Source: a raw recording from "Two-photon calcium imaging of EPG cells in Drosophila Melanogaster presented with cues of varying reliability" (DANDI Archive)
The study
The authors image EPG (head-direction, or compass) neurons in head-fixed Drosophila walking on an air-supported ball, with a bright stripe and/or wind as direction cues. They ask how cue reliability shapes the head-direction signal and how cues are combined and learned.

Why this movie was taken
It is one of many recordings across flies and cue blocks; here the stripe is the only cue, in closed loop (it moves with the fly's turns), after a block pairing stripe and wind. Adult female, fly 33, 60D05/GCaMP7f; brighter means more calcium. The protocerebral bridge runs across the frame; each half maps the full circle of directions. Top: fluorescence, mean of 12 planes. Bottom: rise above each pixel's 20th percentile in the clip; leftover brain movement also shows there. 183 frames over 59.5 s (about 0.33 s apart), 3 volumes averaged per frame, rigid in-plane motion correction, fixed contrast; no scale. The picture is rotated and may be mirrored. The clip is the one with most turning among three random stretches. Ball heading, sampled every 1.5 s: near -41° from 7.5 to 27 s, -50° at 31.5 s, 13° at 33 s, near 2° from 34.5 to 42 s, near -29° from 48 to 54 s, then -48°, -8° and -45°.

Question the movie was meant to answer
Where along the bridge is EPG activity, and how, if at all, do its position and brightness relate to the fly's turning?

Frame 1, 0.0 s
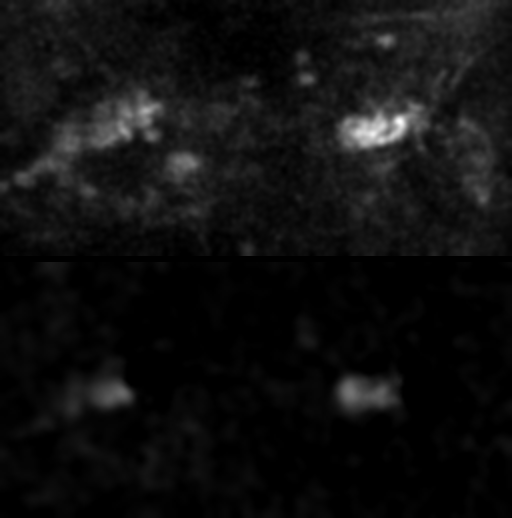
EPG neurons form the fly's compass. From other work, each neuron takes input in one sector of the ring-shaped ellipsoid body and sends its axon to one glomerulus of the protocerebral bridge. Local excitation and broad inhibition confine activity to a single bump on the ring, which appears twice in the bridge, once per half. As the fly turns, PEN neurons carrying rotation signals push the bump around, while visual ring neurons tie it to landmarks through plastic inhibitory synapses. Here the stripe alone, after pairing with wind, must anchor the bump; the test is whether the bump's position follows heading and whether its strength varies with turning.

At the start the compass is already active, holding one calcium peak in each bridge half. GCaMP7f is raised over its own low level in a compact patch toward the inner part of each arm, and the middle of the bridge stays quiet, as expected for one direction represented twice. The patch is somewhat stronger and broader in one half; that same arm is also brighter in raw fluorescence, which probably partly reflects expression or the imaged depth. Both rises are moderate. One frame cannot say whether the bump is stable or moving.

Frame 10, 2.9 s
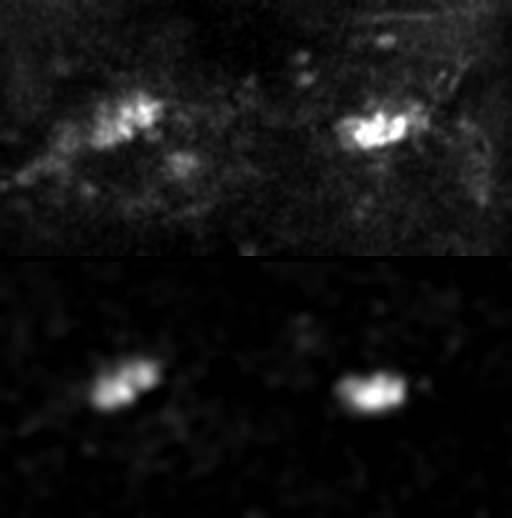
The compass first weakens, then is driven hard as the fly begins to turn. The GCaMP7f rise fades in both bridge halves until about 2.0 s, almost to nothing in the arm that was stronger, then climbs within about a second to well above its starting level. That arm stays bright in raw fluorescence at the low point, so the bump probably did not vanish: if it sits there for much of the clip, the baseline includes it.

The two peaks recover together while neighbouring labelled structures do not brighten to match, which favours shared excitation of matching EPG neurons over brain movement. Both peaks also move slightly the same way along the bridge, by roughly half a glomerulus, toward the midline in one half and away from it in the other, as a small rotation of one bump would produce.

Heading falls from -1° at 1.5 s to -12° at 3 s, so the surge and the small shift coincide with the start of a turn. In other recordings the EPG bump grows with turning speed [PMC5440168], so movement-related drive is the likely cause. Walking speed is not given.

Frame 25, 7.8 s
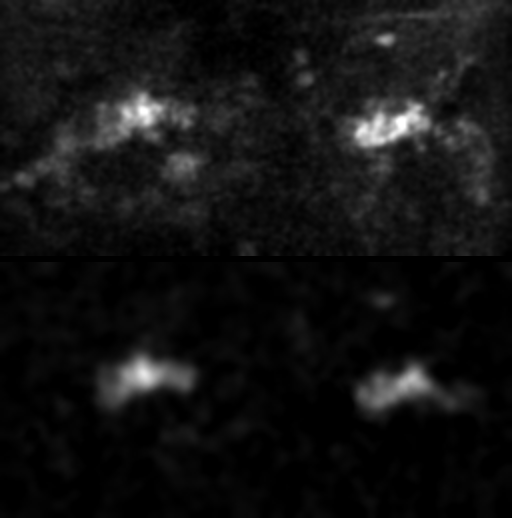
The compass follows a back-and-forth turn under strong drive, then rotates onward with a longer one. At 3.3–4.2 s activity leans toward the midline in one half and away from it in the other (call this forward). At about 4.9–5.2 s both GCaMP7f peaks slip back by roughly half a glomerulus as the brighter arm reaches its strongest. From about 5.6 s activity moves forward again in both halves, the trailing side fading as the leading side brightens, by about one glomerulus by 7.8 s. Neighbouring labelled structures change far less, so this is the paired displacement of one bump on the ring.

The bump also becomes broader and dimmer after 6.5 s. Its stretched form probably reflects newly recruited EPG neurons overlapping with GCaMP7f signal still decaying in those just left; weaker drive could also lower the peak.

Heading goes from -12° at 3 s to 2° at 4.5 s, then falls to -24° at 6 s and -40° at 7.5 s. The bump swings back and forward to match, and 42° is just under one glomerulus at 45° each. PEN neurons, which relay turning, therefore probably drive it; falling heading corresponds to forward movement.

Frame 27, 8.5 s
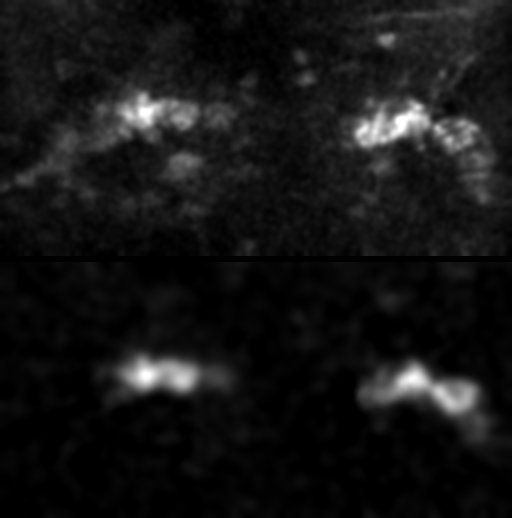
The compass rotation continues and quickens, and the bump strengthens again. In less than a second, EPG axon terminals in the next glomerulus switch from faint to strong in both halves: toward the midline in one arm, away from it in the other. Each lights up in place as a rounded compartment, so activity is handed between fixed groups of neurons. A weaker rise already appears one glomerulus further along in each arm, while the trailing side fades. The previously active glomerulus remains bright, so the bump now straddles two; lingering GCaMP7f calcium probably adds to that overlap.

PEN neurons probably push the bump onward, with local EPG excitation recruiting the leading cells and shared inhibition quieting the trailing ones. The fall in heading to -40° by 7.5 s can account for the shift seen up to 7.8 s, but sampled heading stays near -41° afterwards, so this further step carries the compass beyond the turn. A brief turn between samples, an overshoot of the bump, or a change in its offset from the stripe remain possible; delayed calcium probably explains only part of a whole extra glomerulus.

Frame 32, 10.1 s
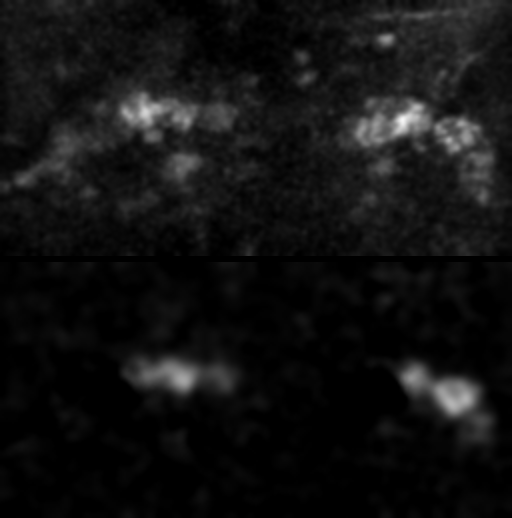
The compass finishes handing activity to the next glomerulus, then the rotation stalls and the drive eases. In both halves the trailing EPG terminals dim first, and by about 9.2 s the rearmost patch in the brighter arm has fallen to its baseline. The newly recruited glomerulus now carries the peak, and its neighbour further along stays weakly active without taking over. Part of the earlier overlap was therefore probably lingering calcium, although broad inhibition may also have quieted the trailing cells.

After about 9.2 s the leading peak holds its place while the GCaMP7f rise weakens in both arms. With sampled heading still near -41°, this fits a fly that has stopped turning and is perhaps walking less, leaving recurrent excitation to hold the direction. Walking speed is not given.

The rearmost patch stays bright in raw fluorescence even at baseline, so that brightness was weak evidence at 2.9 s that the bump persisted; high resting fluorescence could explain it.

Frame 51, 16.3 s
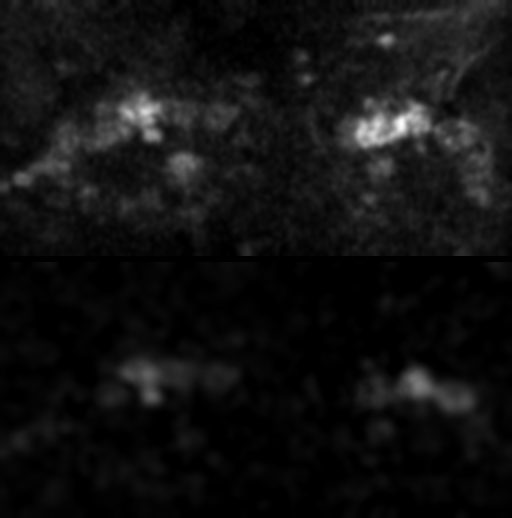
The compass loses drive, then its bump slips back the way it came. Until about 13 s the GCaMP7f peaks fade in both bridge halves with little change of position. From about 14.4 s the trailing glomerulus overtakes the leading one in the brighter arm, and activity shifts correspondingly away from the midline in the other. By 16.3 s a faint rise reaches one compartment further back in each arm, while the furthest leading compartment in the brighter arm is nearly silent. A labelled patch beside the bridge also brightens slightly, so some brain movement may contribute, but the matched reversal favours a real backward shift of roughly one glomerulus.

Sampled heading stays near -41°, so no sustained turn explains this. The weak bump probably drifted, or stripe-responsive ring neurons pulled it back after an earlier error; a brief turn between samples remains possible. The stable hold I suggested at 10.1 s therefore lasted only about three seconds.

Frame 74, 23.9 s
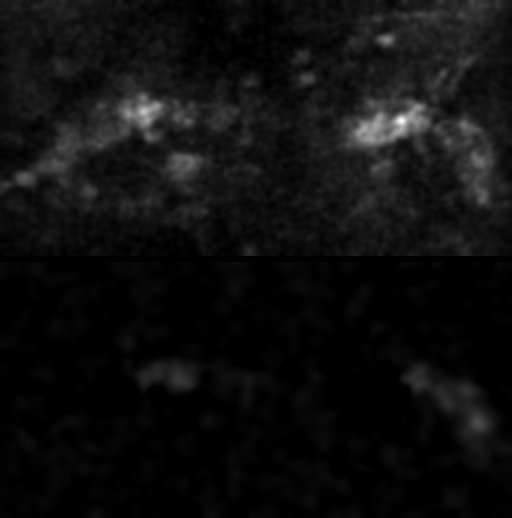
The compass wobbles backward under a brief surge of drive, then moves forward again as it weakens. By 19.0 s EPG terminals in the rearmost active glomerulus of the brighter arm match the peak beside them, and activity in the other arm leans away from the midline. A labelled patch below the bridge brightens too, so movement may add to this.

The rear fades by 21.2 s and is silent at 22.6 s. By 23.9 s a dim, stretched bump has moved forward in both halves, by about one glomerulus in one arm and one to two in the brighter arm. Fine processes beside the bridge also change appearance, so a focus shift may exaggerate the dimming and the extent.

Sampled heading stays near -41°, so compass position and heading probably separate here. The weak bump most likely drifts under loose stripe anchoring; an unsampled turn is possible. The renewed departure weakens my 16.3 s suggestion that the stripe had corrected an error.

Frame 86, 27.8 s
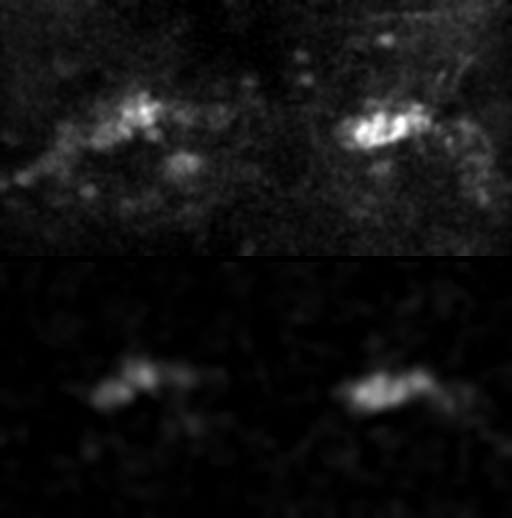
The compass ends its weak, forward-displaced phase with a fast swing back, and drive returns with it as the fly starts to turn. Until about 25.2 s the bump stays dim and stretched. By 26.5 s GCaMP7f strengthens at its trailing end in the brighter arm, while the other arm barely changes. Within about 1.3 s, EPG terminals in the next compartments back then light up strongly, toward the midline in the brighter arm and away from it in the other, as the leading ones fade. The raw signal rises too, with nearby labelled structures fairly steady, so this is a real backward shift, probably of one to two glomeruli.

Heading rises from -41° at 27 s to -27° at 28.5 s, so a turn is under way, in the direction opposite to the one that moved the bump forward before 7.8 s. Restored excitation and PEN input at turn onset probably start the swing. Yet 14° predicts only about a third of a glomerulus, so the rest probably undoes the offset that built up at 8.5 s and during the weak phase, perhaps because the stripe regains its hold once the bump is strong. A larger brief turn between samples cannot be excluded.

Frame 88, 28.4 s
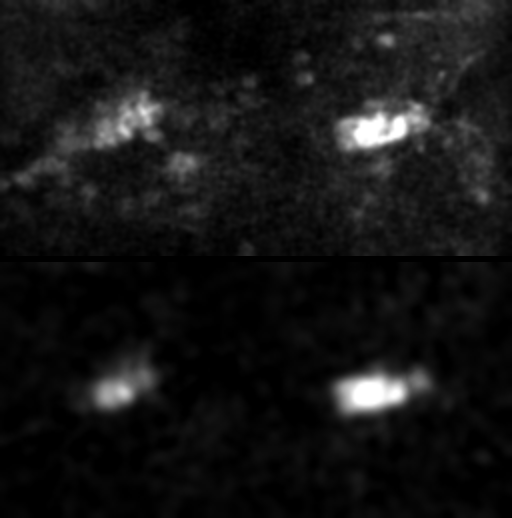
The compass bump condenses as its drive surges, finishing the backward swing. Mostly within the first third of a second, the faint leading tails drop to near baseline in both bridge halves while EPG terminals further back gain calcium: toward the midline in the brighter arm, where the innermost compartment now joins in, and away from it in the other. The brighter arm then strengthens further. The other arm shifts its peak but gains little, and nearby labelled structures change little, so the surge is neuronal rather than a focus change.

Recurrent excitation among the newly dominant EPG neurons probably amplifies the bump, and the broad inhibition it recruits silences the flanks, making it narrower as well as stronger. The unequal gain may reflect expression or imaged depth rather than different drive to each half.

Heading is rising, from -41° at 27 s to -27° at 28.5 s, so turning probably supplies the drive and part of the backward push. The whole swing, about two glomeruli, is still larger than this turn predicts, so re-anchoring by the stripe remains a likely contributor.

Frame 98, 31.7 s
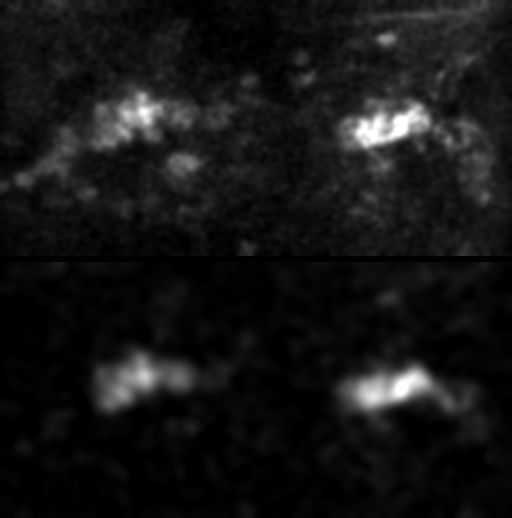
The compass keeps strong drive and tracks a turn back, then swings forward as the fly reverses. At about 29.4 s both peaks dim and spread forward for under a second, away from the midline in the brighter arm and toward it in the other, but by 30.1 s the bump is compact, strong and back. After 31.1 s the forward spread returns: in the brighter arm the leading EPG terminals overtake those behind them, a faint tail appears beyond, and activity in the other arm extends inward. The centre moves forward by about half a glomerulus.

Most labelled structures nearby change little, and the spread is matched in both halves, so focus or movement probably adds only a little.

Heading rises from -27° at 28.5 s to -9° at 30 s, then falls to -50° at 31.5 s. The backward position near 30 s and the forward shift near 31.7 s follow this, in the same sense as at 5–8 s: falling heading, forward movement. PEN rotation input probably drives both; the brief spread at 29.4 s has no counterpart in the sampled heading. The 41° fall predicts about nine-tenths of a glomerulus, so the centre moves somewhat less than expected, perhaps partly hidden by display clipping. If heading rises again, the bump should go back.

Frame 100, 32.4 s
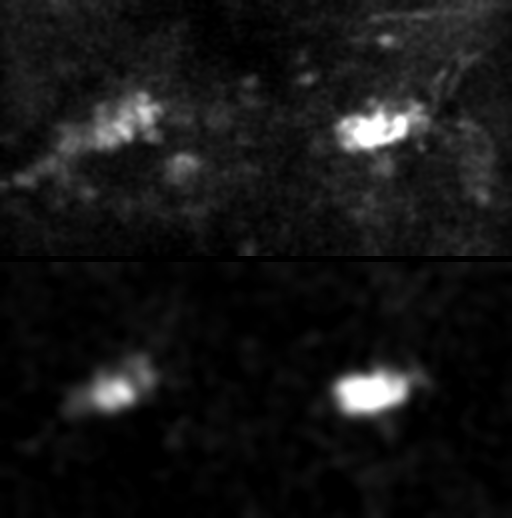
The compass reverses and is driven backward as its activity surges, following a large turn. By 32.0 s the forward tails have faded and the trailing EPG terminals lead again in the brighter arm. By 32.4 s those inner terminals are above the display limit, while the other arm's peak has moved outward, with a faint rise one compartment beyond. The matched shift is more than half a glomerulus. Labelled structures nearby do not brighten with the bump, so the surge is neuronal.

PEN rotation input probably pushes the bump, while extra excitation strengthens it and the inhibition it recruits trims the leading side. Heading rises from -50° at 31.5 s to 13° at 33 s, so rising heading again goes with backward movement, as predicted at 31.7 s. The forward spread just before belonged to the opposite turn. About 63° would predict nearly one and a half glomeruli, so more movement may follow. The 27.8 s swing, which also came as heading rose, fits the same rule in direction, though not in size.

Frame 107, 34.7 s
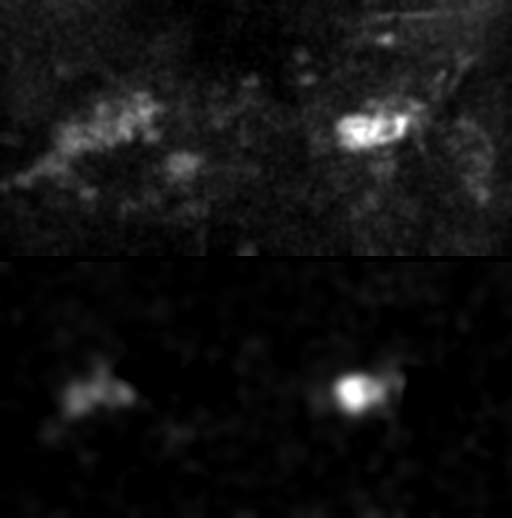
The compass completes its backward shift more slowly as its drive falls. By 33.0 s the other arm has lost most of its forward, inner activity. EPG terminals one compartment further out then gain calcium, matching their neighbours by 34.0 s and slightly exceeding them at 34.7 s. In the brighter arm the forward side dims gradually, leaving the innermost active compartment as the single peak. Nearby labelled structures stay fairly steady, so this is matched neuronal movement, probably half to one further glomerulus.

The extra movement I expected at 32.4 s therefore appears, and the total since 31.7 s, one to one and a half glomeruli, suits the net rise in heading of about 52°. Its timing fits less well: heading is already 13° at 33 s and slips to 2° by 34.5 s, so the turn itself was over and the last part should have gone slightly forward. Slow GCaMP7f decay probably stretches out the handover, and display clipping may have hidden an earlier peak shift in the brighter arm; late stripe correction could also contribute.

The weakening after the turn fits a loss of movement-related excitation: the surges at 2.9, 27.8 and 32.4 s all came while heading was changing. Walking speed is unknown.

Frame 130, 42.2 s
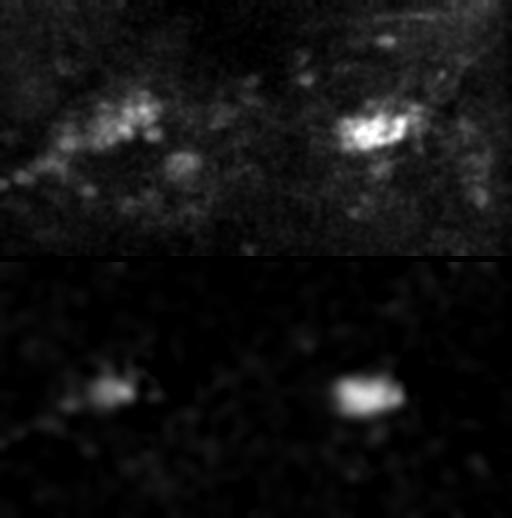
The compass keeps its direction while its drive drains away, then regains strength and moves slightly forward, although sampled heading stays near 2°. Until about 38.6 s both GCaMP7f peaks dim roughly in place, apart from a brief faint rise further back in the brighter arm. By 39.6 s EPG terminals on the leading side of that arm light up beside the former peak, while activity in the other arm leans toward the midline. The bump then holds there, and by 42.2 s the other arm's outer activity has faded, a matched shift of about half a glomerulus.

Labelled beads along the outer bridge sharpen a little from 39.6 s, so a focus change may exaggerate the step, but most other structures nearby stay steady.

Recurrent excitation probably preserved direction during the decline, and the hold at one position for several seconds fits a fly that is not turning. The shift returns the bump to about where it stood at 33.0 s, so it may undo the late backward slide that went beyond the turn. With no sustained turn, drift or stripe re-anchoring is likelier than PEN-driven rotation, though a brief turn could be missed.

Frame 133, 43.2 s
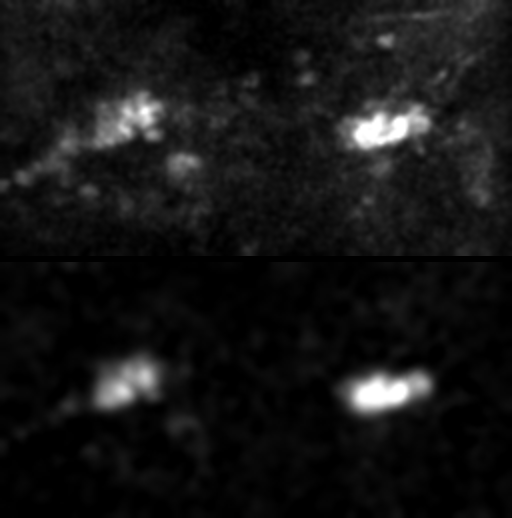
The compass is pushed forward as its drive surges, at the start of a turn. EPG activity first strengthens almost in place, then within about 0.7 s spreads to the leading terminals in both halves: away from the midline in the brighter arm, where a new compartment appears beyond the peak, and toward it in the other, where an inner compartment rises to match its neighbour. By 43.2 s the trailing edge of the brighter arm is fading. The centre has moved a little over half a glomerulus, though display clipping hides the exact peak. A labelled patch below the other arm brightens only faintly, so the surge is mainly neuronal.

PEN rotation input probably recruits the leading cells while inhibition trims the rear. Heading falls from 4° at 42 s to -15° at 43.5 s, so the turn and the forward shift fall in the same second and a half, in the direction seen before, and 19° predicts just under half a glomerulus. The surge comes after about seven seconds of steady heading and weaker activity, which supports turning, or the walking that goes with it, as the source of the drive.

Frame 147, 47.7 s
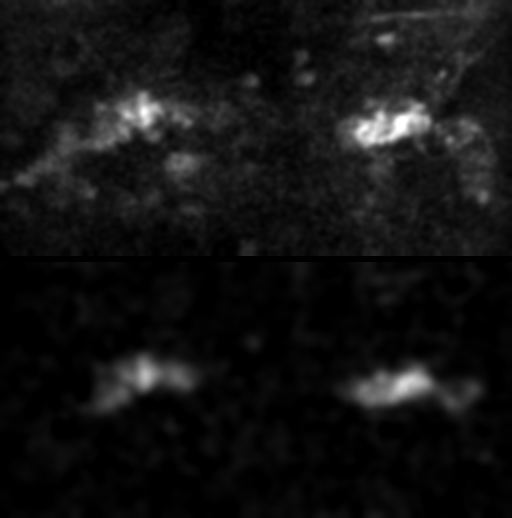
The compass first slips back with a small reverse turn, then loses drive and jumps forward in a weaker, stretched form as the fly turns again. By 44.8 s EPG activity in the brighter arm has retreated toward the midline and its leading compartment has dimmed. Heading returns from -15° at 43.5 s to -7° at 45 s, so this retreat fits a brief correction and the advance at 43.2 s stands as a response to turning. The leading compartment recovers by 46.1 s while the GCaMP7f peak declines, with little further movement until 47.1 s. Within the last 0.6 s, that compartment takes over the peak and another lights up beyond it. In the other arm the outer side fades and a new inner compartment appears, a matched forward shift of nearly one glomerulus since 44.8 s.

Labelled structures beyond the brighter arm also become clearer, so a focus change may exaggerate the spread and dimming.

Heading falls from -7° at 45 s to -11° at 46.5 s and -29° at 48 s, so the late jump coincides with the main turn and PEN-driven rotation is the simplest cause. The fall of about 22° predicts only half a glomerulus, so the bump goes further than the sampled turn, as it did at 8.5 s.

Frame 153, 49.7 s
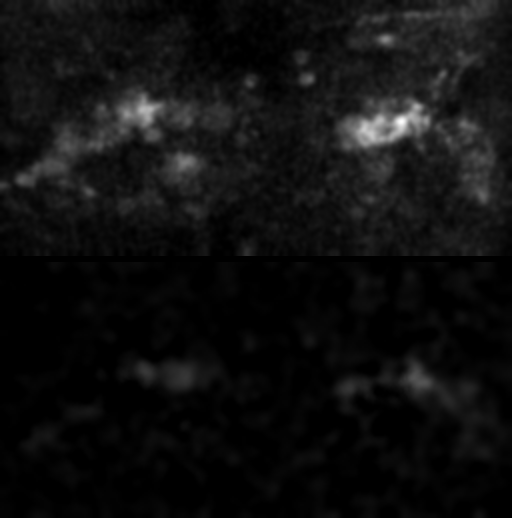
The compass completes its forward shift mainly by silencing the EPG neurons behind, then loses most of its drive. In the brighter arm the trailing terminals nearer the midline recover slightly at 48.4 s, then fall to near baseline by 48.7 s, leaving the compartment that took over the peak and a weaker one beyond it. In the other arm the outer terminals fade while the inner compartment holds on longer, so the centre moves forward in both halves. After 49.0 s the remaining peaks dim roughly in place, and the faint patches at their edges by 49.7 s are too weak to read as a new shift.

The trailing cells probably stopped firing and their GCaMP7f calcium decayed, perhaps helped by broad inhibition. Nearby labelled structures do not dim with the bump, so the decline is mostly neuronal.

Sampled heading is steady near -29° from 48 s, yet the centre goes forward by about one more glomerulus. The bump therefore ends beyond where this turn should leave it, as after 8.5 s: the direction fits the heading link but the offset has probably slipped. The fading fits loss of movement-related excitation, as after the 33 s turn, but walking speed is unknown.

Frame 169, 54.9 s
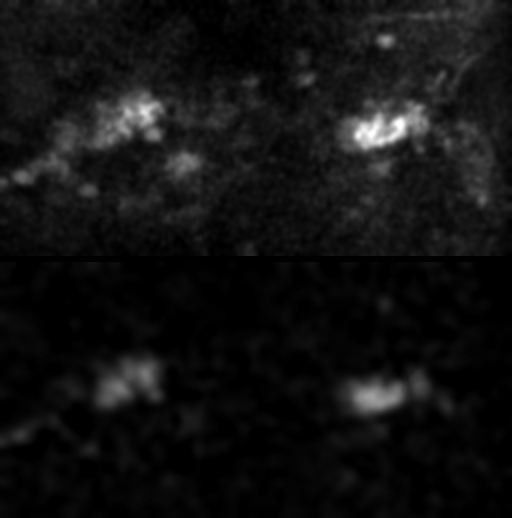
The compass nearly goes silent, splits between two positions, then re-forms at the rear one as drive returns. From about 50.7 s a weak patch of EPG terminals appears near the midline in the brighter arm while the forward patch persists, so by 51.3 s that arm holds two similar patches; the other arm has almost faded. By 52.3 s terminals further back are faintly active in both halves, toward the midline in the brighter arm and away from it in the other. This weak activity also sinks, leaving only traces by 53.9 s. Within the next second, strong GCaMP7f peaks appear near the same rear positions, about one and a half glomeruli behind those at 49.7 s. A bead at the outer end of the other arm brightens at 52–54 s, so a small focus shift may affect the faint patches, but not the surge.

Sampled heading stays near -29° until 54 s, so the change from forward to rear position is not turn-driven. It appears as a jump between separate patches rather than a slide, which suggests that stripe input or subthreshold activity favoured the rear position before recurrent excitation rebuilt the bump there. Heading then falls to -48° at 55.5 s, so the return of drive coincides with a turn. The new position lies close to where the strong bump sat at 31.7 s, with heading near -50°, so the compass has probably recovered its earlier offset.

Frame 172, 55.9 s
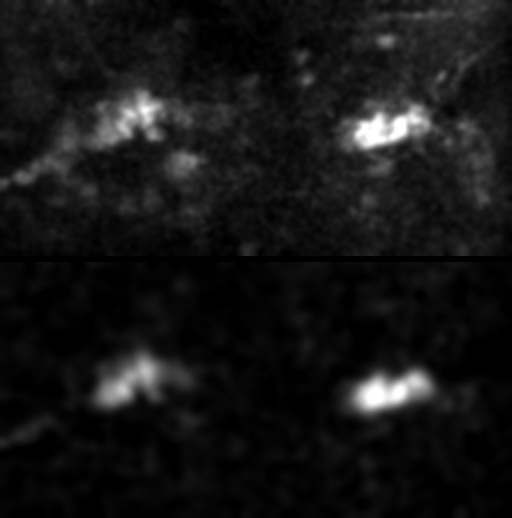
The compass gains strength first, then its activity extends forward. Within a third of a second, the EPG terminals already active in the brighter arm pass the display limit, while the other arm brightens more modestly. By 55.9 s the leading compartment of the brighter arm, away from the midline, has climbed from faint to strong. In the other arm the peak leans toward the midline and a weak compartment appears beyond it. Labelled structures nearby do not brighten along with the bump, so this is neuronal. The trailing terminals remain strong, so the bump has widened forward rather than moved a full glomerulus; lingering GCaMP7f calcium or clipping may hide more movement.

Heading falls from about -29° at 54 s to -48° at 55.5 s, which predicts a forward shift of just under half a glomerulus, close to what the centre shows. PEN input during that turn probably recruits the leading cells. Position now matches that at 31.7 s, when heading was also near -50°, so the offset looks restored along with the drive. If the link holds, the return to -8° by 57 s should push activity backward by nearly one glomerulus.

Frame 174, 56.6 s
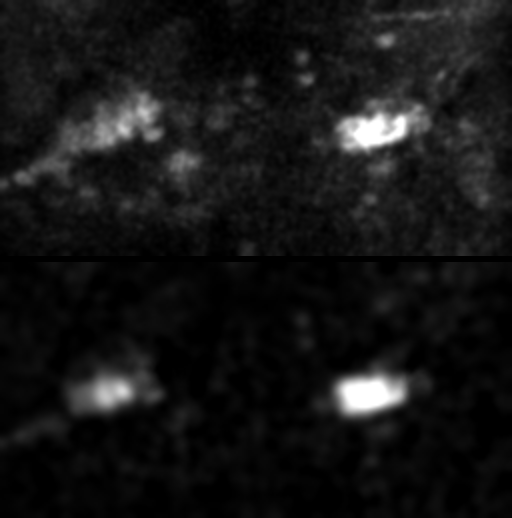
The compass swings backward as its drive surges, matching the shift predicted at 55.9 s. By 56.2 s the leading EPG terminals in the brighter arm have dimmed while the innermost ones, toward the midline, begin to light up. By 56.6 s the former are near baseline and the latter exceed the display limit. In the other arm, inner activity fades and a compartment further out gains calcium. This paired shift is roughly one glomerulus, close to the rise in heading from -48° at 55.5 s to -8° at 57 s.

PEN rotation input probably recruits the trailing cells, while inhibition quiets the leading ones. The other arm does not brighten overall, so the surge is unequal. Nearby labelled structures change only slightly, making a focus artefact unlikely.

Strong GCaMP7f signal clears here within about 0.7 s, so the slower handover at 34.7 s probably reflected continued firing more than slow indicator decay. As at 33 s, the heading link holds best during a large turn with a strong bump.

